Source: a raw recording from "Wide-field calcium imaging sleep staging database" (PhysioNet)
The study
The collection holds widefield GCaMP recordings of 12 mice at 16.81 Hz, with each 10 s epoch scored by the authors as wake, NREM sleep, REM sleep or artefact. As its name says, it is a sleep-staging database.

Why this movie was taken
It is one recording of many, from mouse Ms11. This minute was picked to include a change of scored state if there was one, not for what it shows, and it may be uneventful. The authors' scores are awake for 0-30 s and NREM sleep for 30-60 s. The whole dorsal cortex is imaged live through the calcium sensor GCaMP (variant and genotype not stated); single cells are not resolved. It is a single view, front of the brain apparently up. Mid-grey is baseline, white +1.5%, black -1.5%, with one contrast throughout; outside the brain is black. The small round spots inside the brain outline are not explained. The 504 frames span 0-60 s, about 0.12 s apart, each the mean of 2, enlarged 4-fold. Scale not recorded. The data are shown as the authors processed them: the whole-brain mean appears to have been removed, so shared slow waves are hidden and regions can look opposed.

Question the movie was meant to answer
Does the spatial pattern or timing of cortical calcium signals differ between epochs scored awake and NREM sleep, and if so, where and when?

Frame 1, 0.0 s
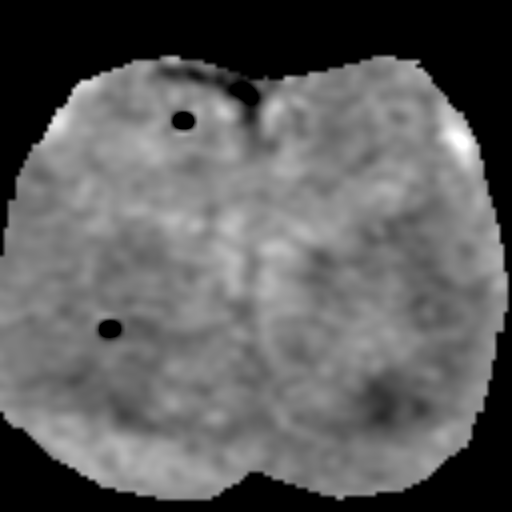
The dorsal cortex of a living mouse is being watched as linked populations: frontal and motor areas toward the nose, somatosensory areas at mid-length and to the sides, retrosplenial cortex along the midline and visual cortex at the back. When neurons fire, calcium enters them and GCaMP fluoresces more, so each point reports pooled activity of many cell bodies and processes, smoothed by sensor kinetics. In other work, waking cortex shows varied regional activity tied to movement and sensation, whereas in NREM sleep thalamocortical networks alternate between active and silent states, producing slow waves that often travel. The recording asks whether this change alters regional calcium patterns. With the whole-brain mean apparently removed, each signal means more or less than the rest of the brain, not absolute firing.

The mouse is scored awake, and most cortex sits near baseline with only patchy differences. Medial cortex is slightly high at mid-length, while posterior cortex, probably visual, is relatively low in both hemispheres, more so in the one without the round spots. Both frontolateral margins are high, but edge or blood-flow effects could contribute there, as at the deep anterior midline deficit, probably a vessel. One frame cannot reveal rhythm or identify wakefulness.

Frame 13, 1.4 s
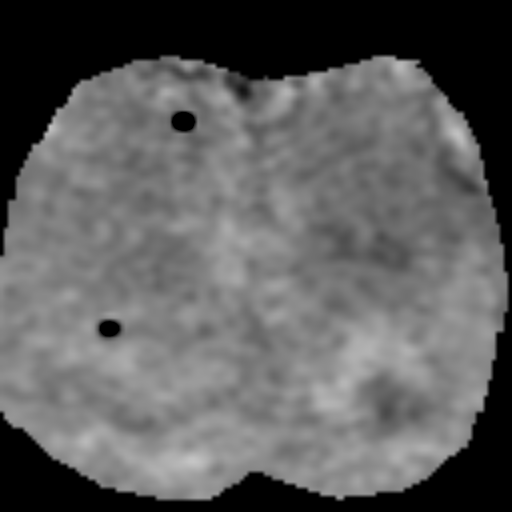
The awake cortex is shifting its regional balance within a second, without a brain-wide travelling pattern. In the hemisphere without the round spots, cortex at mid-length, probably somatosensory, falls below the brain mean at 0.2 s, recovers partly by 0.5 to 1.0 s, then dips again at 1.2 to 1.4 s. The opposite hemisphere shows a weaker counterpart at 0.2 and 1.2 s, as might be expected if callosal or shared thalamic input links the two sides. Two dips do not make a rhythm, and mean removal means other areas rising could produce the same relative fall.

Posterior cortex is less symmetric: by 1.4 s the low visual patch has largely faded on the spotted side but persists on the other, where neighbouring, probably parietal-visual, cortex is now relatively high. Medial cortex stays slightly high.

The anterior midline deficit changes shape and fades, so a fixed vessel alone does not explain it; blood flow or brain motion is likelier than neuronal activity.

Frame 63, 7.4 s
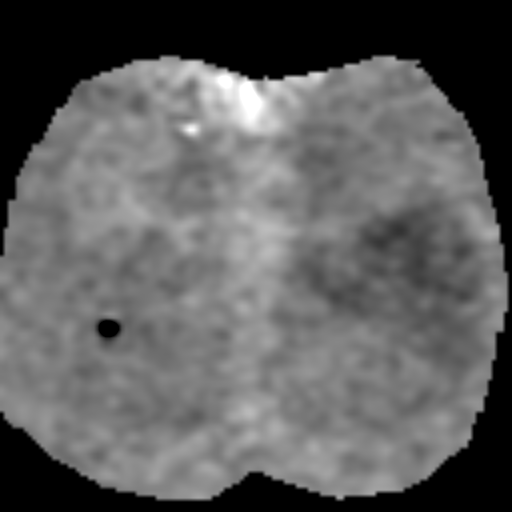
The awake cortex now holds a more lasting imbalance: lateral, probably somatosensory, cortex opposite the spotted hemisphere sinks below the brain mean, while medial cortex rises. The lateral deficit is broad by 3.5 s, deepest at 4.4 s (about -0.9%), weaker at 5.4 to 6.4 s and deep again at 7.4 s. Its counterpart in the other hemisphere is faint, so shared callosal or thalamic drive alone would not explain it; reduced local firing, perhaps with lower sensory drive, is one possibility.

Medial cortex is clearly high at 4.4 s and, by 7.4 s, along nearly its whole length, probably including retrosplenial cortex. Mean removal could exaggerate this opposition. The visual low is back near the mean by 5.4 s, when the neighbouring parietal-visual high is broad; that high fades only after about 6.1 s, so the two did not end together.

The anterior midline swings from high to strongly low at 5.4 s and back to high, favouring blood flow or motion there, and either could also contribute to the medial rise. The front spot flips from dark to bright between two successive frames at 6.8 s without any matching jump in the cortex, so it is a poor gauge of brain movement. Wake alone thus includes second-scale regional swings.

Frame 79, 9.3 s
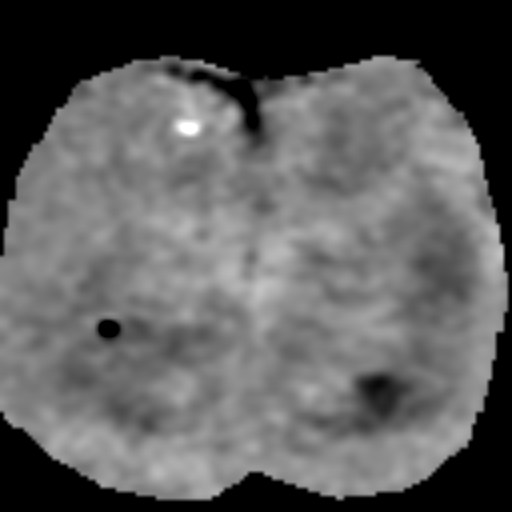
The awake cortex's relative low is moving from somatosensory to visual territory. In the hemisphere opposite the spots, the somatosensory deficit retreats to its lateral part by 8.0 to 8.3 s and is weaker by 9.3 s. A compact low in posterior, probably visual, cortex appears at 8.0 s and deepens through 8.7 to 9.3 s. The two lows coexist, so this looks more like separate areas changing activity than one wave crossing the cortex. Posterior cortex on the spotted side falls more weakly and diffusely, so shared visual thalamic or callosal drive could be falling, with an added local decrease on one side.

Mid-length cortex flanking the midline, perhaps limb sensorimotor areas, is briefly high on both sides at 8.3 to 8.7 s; movement is possible but was not recorded here.

The anterior midline reverses from high to a branching, vessel-shaped low while the front spot brightens, so blood flow or brain motion remains likelier than neuronal firing there.

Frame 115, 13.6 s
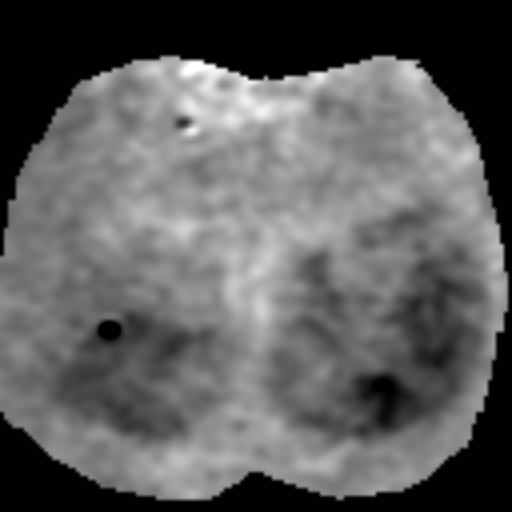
The awake cortex first evens out, then its posterior half falls below the brain mean on both sides. Near 10.3 s cortex flanking the mid-length midline, perhaps limb sensorimotor and parietal, is briefly high in both hemispheres while the compact visual low persists, so shared drive and local deficit coexist. The visual and somatosensory lows fade through 10.7 to 11.5 s, return mildly at 12.2 s, and by 12.9 s span visual and parietal cortex in both hemispheres, with medial cortex high between them. This bilateral onset fits a shared drop in thalamic or callosal drive, or a frontal and medial rise exaggerated by mean removal. By 13.6 s the hemisphere opposite the spots is lower, from lateral somatosensory to visual cortex.

The deepest visual low recurs at its 9.3 s site but is now hooked and streaked like vessels, so blood flow may contribute, weakening my earlier reading of a purely local drop in activity.

Frontolateral cortex on the spotted side, possibly orofacial, flares from 11.2 to 11.5 s and is mostly gone by 12.2 s; an edge effect is possible. The front spot gradually becomes a dark-bright pair, as slight drift would produce, while the anterior midline turns high.

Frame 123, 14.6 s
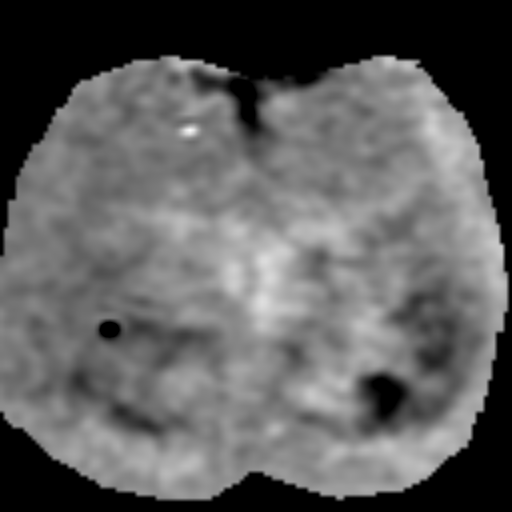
The awake cortex is recovering from its shared posterior low, leaving one local deficit in probable visual cortex opposite the spotted hemisphere. The broad lows hold until about 14.2 s, then fade on both sides by 14.6 s, as expected if common thalamic or callosal drive were returning. Cortex just medial to the deficit, perhaps medial visual or parietal, rises above the brain mean, so neighbouring populations now diverge sharply. Lateral somatosensory cortex stays partly low, and mid-length medial cortex stays high, reaching about +0.9% at 14.6 s.

The visual hook fills into a compact patch by 14.1 s, which weakens the vessel-only reading; locally reduced firing is plausible, though blood flow is not excluded. The patch sits at the bottom of the display range, so its true depth is unknown. On the spotted side only thin, possibly vascular, streaks stand out.

The anterior midline reverses from high to a deep, branched, vein-like low between 14.0 and 14.4 s, just as the broad lows begin to lift. Venous blood volume or brain motion could therefore contribute to that release, whereas the compact visual low persists through the reversal and is less likely to share its cause.

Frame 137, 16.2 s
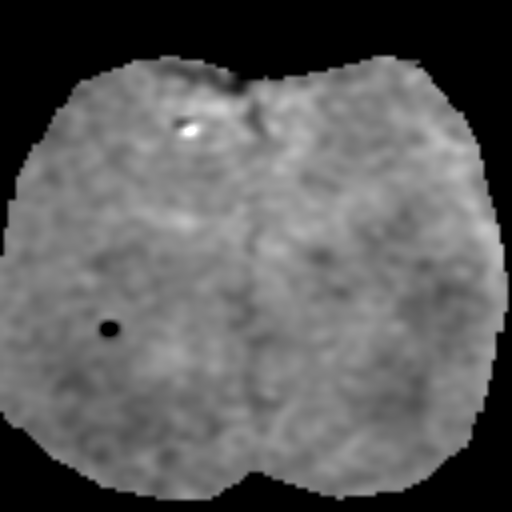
The awake cortex holds its regional imbalance for almost a second, then evens out in about another second. From 14.6 to 15.4 s medial cortex stays above the brain mean, and the compact visual low opposite the spotted hemisphere persists beside its parietal-visual high. Medial cortex then falls from about +0.7% at 15.1 s to +0.1% by 15.9 s, and the sharp high beside the visual low fades. The visual low itself lifts more gradually, from about -1.3% at 15.0 s to -0.3% at 16.2 s. Such a joint release fits the end of a shared input or state, although mean removal can link the opposing changes. A second-long recovery could reflect neuronal calcium or blood volume, so its speed does not choose between them.

By 16.2 s only weak posterior lows remain on both sides, with a mild lateral somatosensory low opposite the spots. Posterior midline cortex, probably retrosplenial, has slipped slightly below the mean.

The anterior midline deficit, with a thin, vessel-like extension at 15.6 s, lifts between about 15.7 and 16.2 s, overlapping the visual recovery. Its earlier course is hidden at the bottom of the display range, so a shared vascular or motion contribution cannot be excluded by timing.

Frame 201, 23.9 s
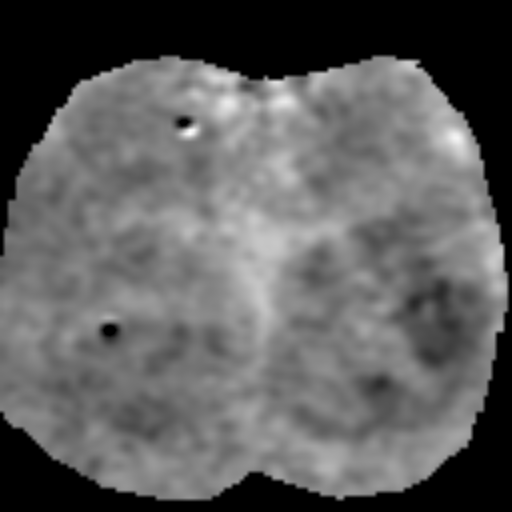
The awake cortex first raises its posterior areas on both sides, then returns to its earlier imbalance, medial cortex above the brain mean and lateral cortex below it. At 17.5 s lateral and visual cortex opposite the spots is still mildly low. From about 18.4 to 19.7 s parietal-visual cortex is high in both hemispheres (roughly +0.2 to +0.5%), including the usual visual-low site, around a narrow, slightly low midline. The symmetry fits shared thalamic or callosal drive; the narrow midline may be a vein. Most regions are near baseline by 20.0 s. A shallow, wedge-shaped low then occupies somatosensory cortex opposite the spots through 22.5 s. By 23.9 s lateral somatosensory cortex there is deeply low, the compact visual low is back, and midline cortex is high. Recurrence at similar sites suggests a preferred network pattern, probably set by anatomical connections, although the lateral low's dark flecks could include blood-flow signal.

The frontolateral margin opposite the spots flares at 21.5 s and again from about 22.3 to 24 s, overlapping a shorter, weaker flare on the spotted side near 22.5 s, before this imbalance deepens. Orofacial activity could produce a two-sided flare, but edge motion is also possible: the anterior midline turns strongly low then and high by 23.9 s. One such sequence cannot establish cause.

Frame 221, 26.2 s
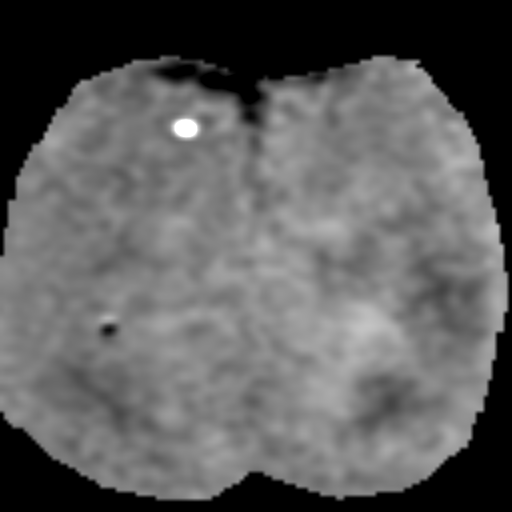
The awake cortex replays part of its earlier sequence: a broad lateral and posterior low breaks up, leaving a compact visual low beside a growing parietal-visual high. The imbalance weakens at 24.2 s, then sharpens by 24.7 s opposite the spots, where a high arm runs from medial cortex along the front of the somatosensory low, probably near the motor-sensory border. That edge suggests functional areas changing separately, although mean removal could exaggerate their opposition.

By 25.0 s the medial high spreads toward parietal-visual cortex and the somatosensory low eases, while the visual low stays deep. Recovery at different times argues against one shared input controlling both lows. The pattern sharpens once more near 25.8 s. By 26.2 s the lows are mild, yet the parietal-visual high opposite the spots is at its strongest so far (about +0.5%), so that population has not returned to the mean.

The posterior low on the spotted side shrinks to a thin oblique streak, probably vascular. The anterior midline darkens by 24.7 s, whereas the front spot switches to bright almost within one frame at 25.3 s without the cortex jumping, so the spot does not track brain motion well; the visual low outlasts each change.

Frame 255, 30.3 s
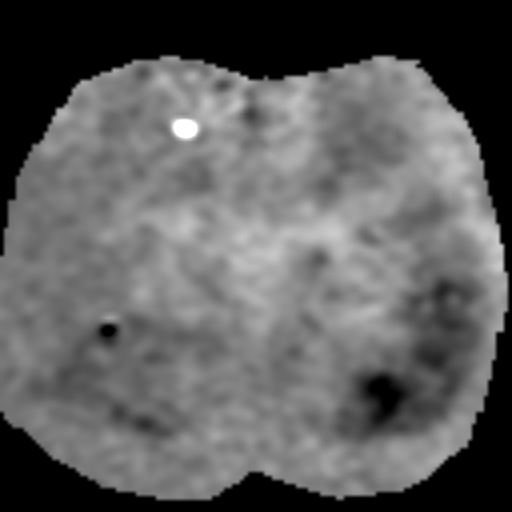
The cortex keeps its parietal-visual high, then returns to its familiar imbalance just as the authors' score changes to NREM. The visual and lateral somatosensory lows opposite the spots fade unevenly until 28.5 s, while the parietal-visual high persists at about +0.2 to +0.6%. Both lows are back at 28.7 s as mid-length medial cortex rises, and the visual low deepens from 29.4 s. Near 30.1 s cortex flanking the mid-length midline, probably limb sensorimotor and parietal, is also high in both hemispheres. By 30.3 s the lows form an arc along lateral and posterior cortex, deepest in the compact visual patch (about -1.4%). The spotted side has only a weak posterior low and a thin, possibly vascular streak.

The rebuilding starts more than a second before 30 s and uses sites already seen in wake, so it is not by itself a NREM signature. Scores cover 10 s epochs, so drowsiness could have begun earlier, but one frame past the boundary cannot show that. The last drop, about 0.5% in roughly a tenth of a second, is faster than GCaMP usually decays, and the anterior midline jumps upward with it. Pulsation, motion or mean removal therefore probably sharpens a slower fall in firing.

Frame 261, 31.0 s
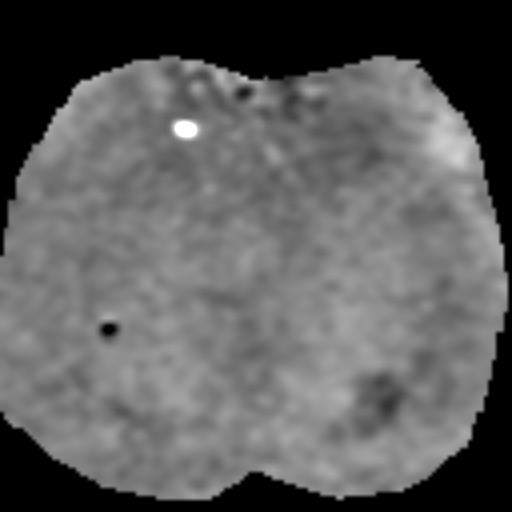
The cortex trades its medial high for a two-sided high flanking the midline, then evens out. Medial cortex falls back within about 0.1 s. From 30.5 to 30.9 s, parietal and probably limb sensorimotor cortex is high again in both hemispheres, as near 30.1 s, more strongly opposite the spots, and reaches toward medial visual cortex, while midline retrosplenial cortex slips slightly below the mean. This symmetry would suit callosal or shared thalamic input, with the rise ending by 31.0 s.

Meanwhile the lateral and visual lows opposite the spots shrink unevenly: weak at 30.7 s, back at 30.8 s, then weaker, leaving a faint visual patch. Reversals this quick strain GCaMP's usual decay, so pulsation or motion may add to a neuronal decrease.

Flanking highs also appeared near 8.5 and 10.3 s in wake, so this is not yet a NREM signature; mean removal would hide any slow wave shared by all areas. The frontolateral flare opposite the spots at 31.0 s could be orofacial activity or an edge effect.

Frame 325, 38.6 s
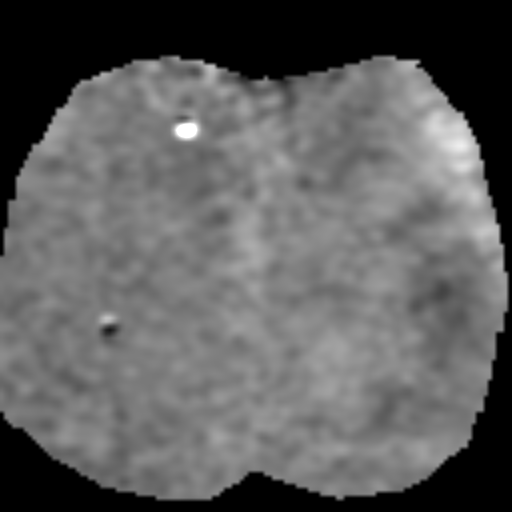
In the first seconds scored NREM, posterior cortex begins to swing strongly on both sides against frontal cortex. Lateral somatosensory and visual cortex opposite the spots sink together three times, at about 32.0, 32.5 and 32.9 s, each for a few tenths of a second while medial cortex rises. At 32.3 s, between the first two dips, posterior cortex is high in both hemispheres. Further two-sided posterior highs come near 33.6, 36.5 and 37.4 s. Such alternation fits NREM slow-wave rates, and in anaesthetised mice front and back cortex oppose each other in this band as waves travel [PMC5648115]. It forms no steady rhythm, and the anterior midline brightens during the early dips, so pulsation or breathing may contribute.

The two lows then partly uncouple: from 34.3 to 35.6 s the lateral low returns while visual cortex stays near or above the mean, suggesting partly separate inputs. By 36.1 s a compact high occupies probable limb sensorimotor cortex opposite the spots. At 37.3 s a broad parietal-visual high flanks a low midline, more weakly on the spotted side; wake showed this arrangement near 19 s, and a thin, vessel-like midline line at 36.1 s suggests a venous contribution.

By 38.6 s the contrast is weak, with a lateral low and frontolateral flare opposite the spots.

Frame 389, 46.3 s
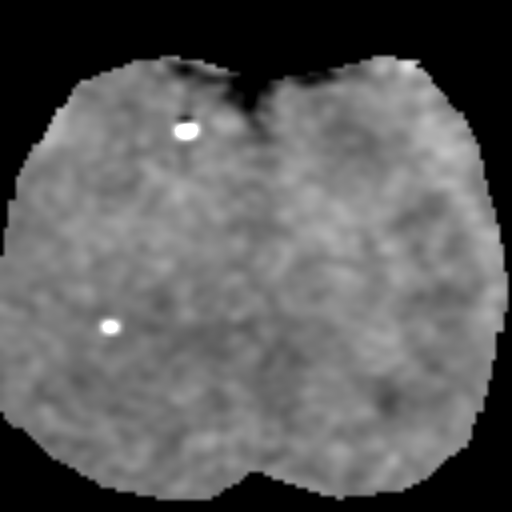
In NREM-scored sleep, the cortex rebuilds its somatosensory imbalance over several seconds, with faster posterior events laid over it, then releases it. At 39.7 s posterior cortex falls on both sides with the lateral low while medial cortex rises along much of its length, much as in wake. Opposite the spots the lateral low then persists, reaching about -0.65% at 40.4 and again near 42.5 s, and fades by about 45.7 s. A second low focus, perhaps limb or trunk cortex, accompanies it, while a medial high borders its front at 43.8 s. Reduced thalamic drive or local firing could produce this, but the branching dark threads within it suggest a blood-vessel contribution.

Visual cortex behaves separately: near 42.1 s parietal-visual cortex flares in both hemispheres (about +0.4%) for roughly 0.4 s while the lateral low continues. Such a brief, symmetric rise fits an active phase of shared thalamic or callosal drive, as in NREM slow waves, though one event cannot identify sleep. A compact visual low shows at 40.4 and 43.8 s and is clear near 46.2 s, so the uncoupling is only partial. By 46.3 s retrosplenial cortex is slightly low.

The rear spot flips from dark to bright between successive frames at 45.3 s with no matching jump in the cortex, so it is not by itself evidence of brain motion.

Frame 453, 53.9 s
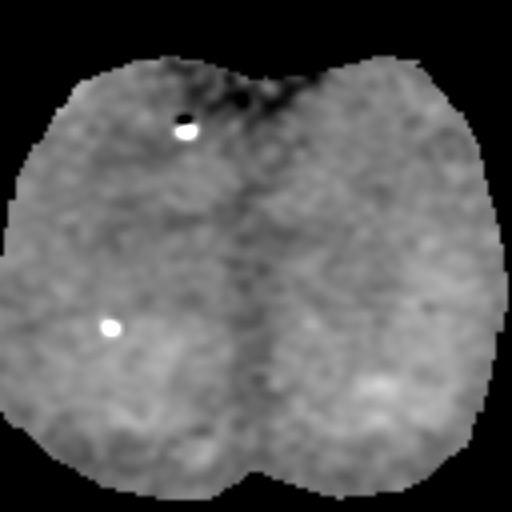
The cortex, still scored NREM, reverses its usual imbalance: lateral and then posterior areas rise above the brain mean while the midline falls below it. From 46 to 50 s lateral somatosensory cortex opposite the spots stays close to the mean with brief dips, and the midline is low along much of its length near 48.7 and 49.4 s. Lateral cortex then rises from about 50.6 s and stays near +0.2%, while posterior cortex is low on both sides at 51 to 52 s. Posterior cortex opposite the spots turns high from about 53.3 s, and parietal-visual cortex is high in both hemispheres at 53.9 s, brightest near the earlier compact visual low. These populations can therefore swing either way, and the final symmetry fits shared thalamic or callosal drive. The lateral rise leads by nearly three seconds, far longer than the roughly 0.16 s a slow wave took to cross mouse cortex under anaesthesia [PMC5648115], so separate changes in regional drive are likelier than one travelling wave.

The midline low now runs the brain's length and joins the dark anterior midline, as a midline venous sinus would, though retrosplenial cortex may contribute. Wake showed a similar, narrower arrangement near 19 s, so it is not a NREM signature. The front spot's dark half deepens gradually, so slow drift is possible.

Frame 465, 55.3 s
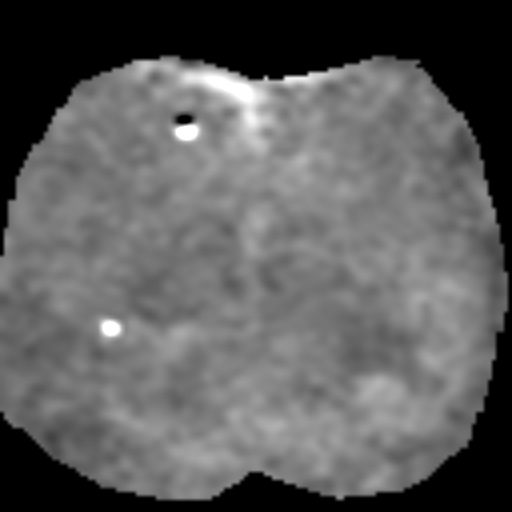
The cortex, still scored NREM, turns its parietal-visual high off and on within half a second, then breaks it into smaller patches. The high nearly vanishes at 54.2 s and returns on both sides at 54.4 s, stronger opposite the spots, while lateral somatosensory cortex there stays high throughout. Shared thalamic or callosal drive could switch both posterior areas, and mean removal would link the low midline inversely. In other work NREM slow activity cycles this fast, but two peaks do not establish a rhythm, and pulsation could contribute.

By 55.1 s a compact high occupies the earlier visual-low site opposite the spots, with lateral somatosensory cortex also high and lower cortex between them. Local populations are probably separating as the shared drive fades; both highs weaken by 55.3 s.

The anterior midline reverses from low to strongly high, spreading along its branches, as a venous signal would. The front spot's bright half is pinned at the limit of the display range, so it cannot show whether the brain moved.

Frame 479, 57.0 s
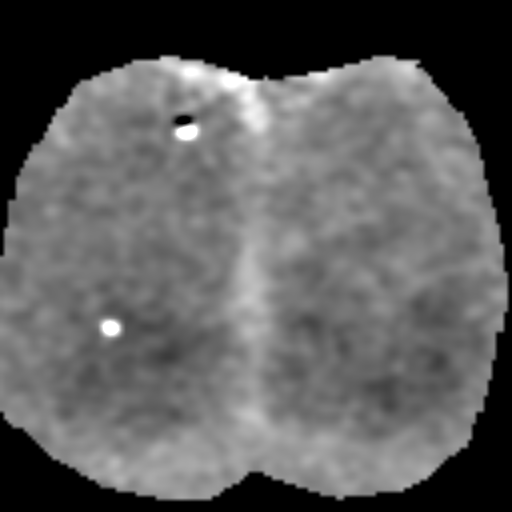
The cortex, still scored NREM, swings from local visual and somatosensory highs to a two-sided posterior low with a high midline, reversing its 53.9 s arrangement in about three seconds. Opposite the spots, both highs strengthen at 55.6 s, so their weakening at 55.3 s was only a dip. Cortex flanking the mid-length midline, probably limb sensorimotor and parietal, sinks on both sides as they persist to 55.9 s. By 56.2 s both highs are gone; a fall within about 0.3 s is quick for GCaMP decay alone, so mean removal as the midline brightens probably adds to a stop in local firing.

Parietal-visual cortex then falls in both hemispheres, clearly by 56.8 to 57.0 s, including the former visual-high site. That symmetry fits withdrawal of shared thalamic or callosal drive, as in a NREM silent phase, but wake showed a similar low near 12.9 s.

The midline high starts narrow at 56.2 s, with branches along the front margin and toward the back, so its outline is that of a venous sinus, whose blood is known to distort nearby fluorescence [PMC12119086]; retrosplenial activity may add to it as it widens. Its appearance shows that the midline low is not constant in NREM. The front spot stays saturated and cannot test for motion.

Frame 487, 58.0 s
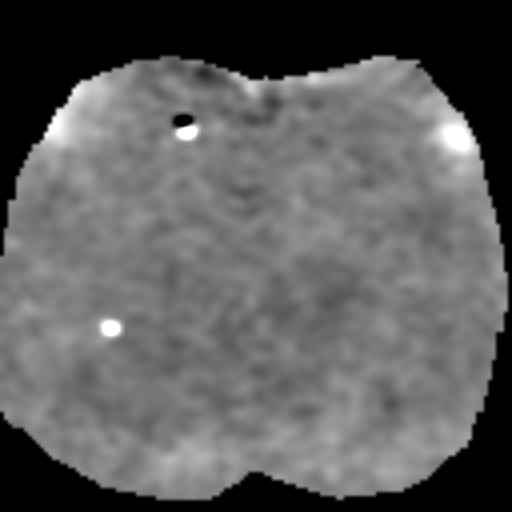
The cortex, still scored NREM, releases its two-sided posterior low and midline high together. Both ease at 57.1 s, rebound at 57.4 s with the compact visual low opposite the spots standing out again, then decline to near baseline by 58.0 s, leaving only faint central and posterior lows. Such joint waxing and waning suits shared thalamic or callosal drive returning to posterior cortex, but mean removal would also link the two. The release takes about half a second. Comparable two-sided releases occurred in wake, for example after 14.2 s, so it does not distinguish NREM.

Frontolateral cortex meanwhile flares, from 57.4 s opposite the spots and more strongly on the spotted side only by 58.0 s. Orofacial activity, perhaps a twitch or brief arousal, is possible. However, the anterior midline turns from high to threaded dark as the flare begins, the pairing seen at 22.5 s in wake. That recurrence strengthens an edge-motion or vascular explanation, and the saturated front spot cannot rule motion out.

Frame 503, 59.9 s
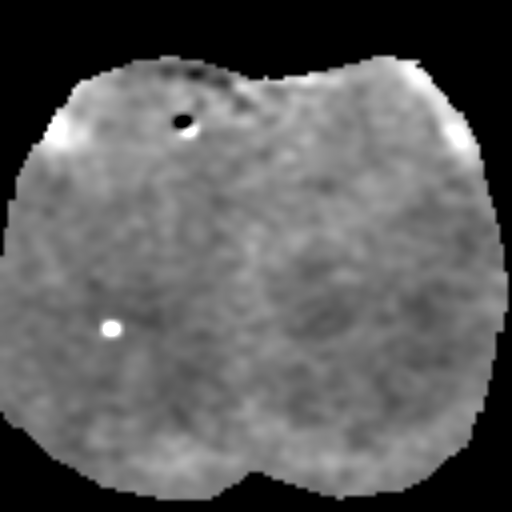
The cortex, still scored NREM, ends the minute in weak, quickly changing regional imbalances rather than its deep lateral and visual lows. Posterior cortex dips mildly on both sides at 58.3 s and partly recovers by 58.6 s, when a streaked lateral somatosensory low stands out opposite the spots. From 58.9 to 59.5 s, mid-length cortex flanking the midline, probably limb sensorimotor, rises slightly in both hemispheres, more opposite the spots, while posterior cortex stays low. By 59.9 s that rise gives way to a narrow midline high with a small low beside it. Shared thalamic or callosal input could drive this, but a similar flanking high appeared in wake.

Both frontolateral flares are still bright when the recording ends, after at least two seconds, and the spotted-side one widens. The front spot's bright half shrinks between 58.6 and 58.9 s; such spots have also switched with no cortical shift, so this is weak evidence of motion. Sustained orofacial activity or an edge effect remains possible.

Across this minute, no single regional pattern separates NREM from wake. Faster two-sided posterior swings were larger from 30 to 45 s but have now subsided to wake levels, and any slow wave shared by the whole cortex would be hidden.

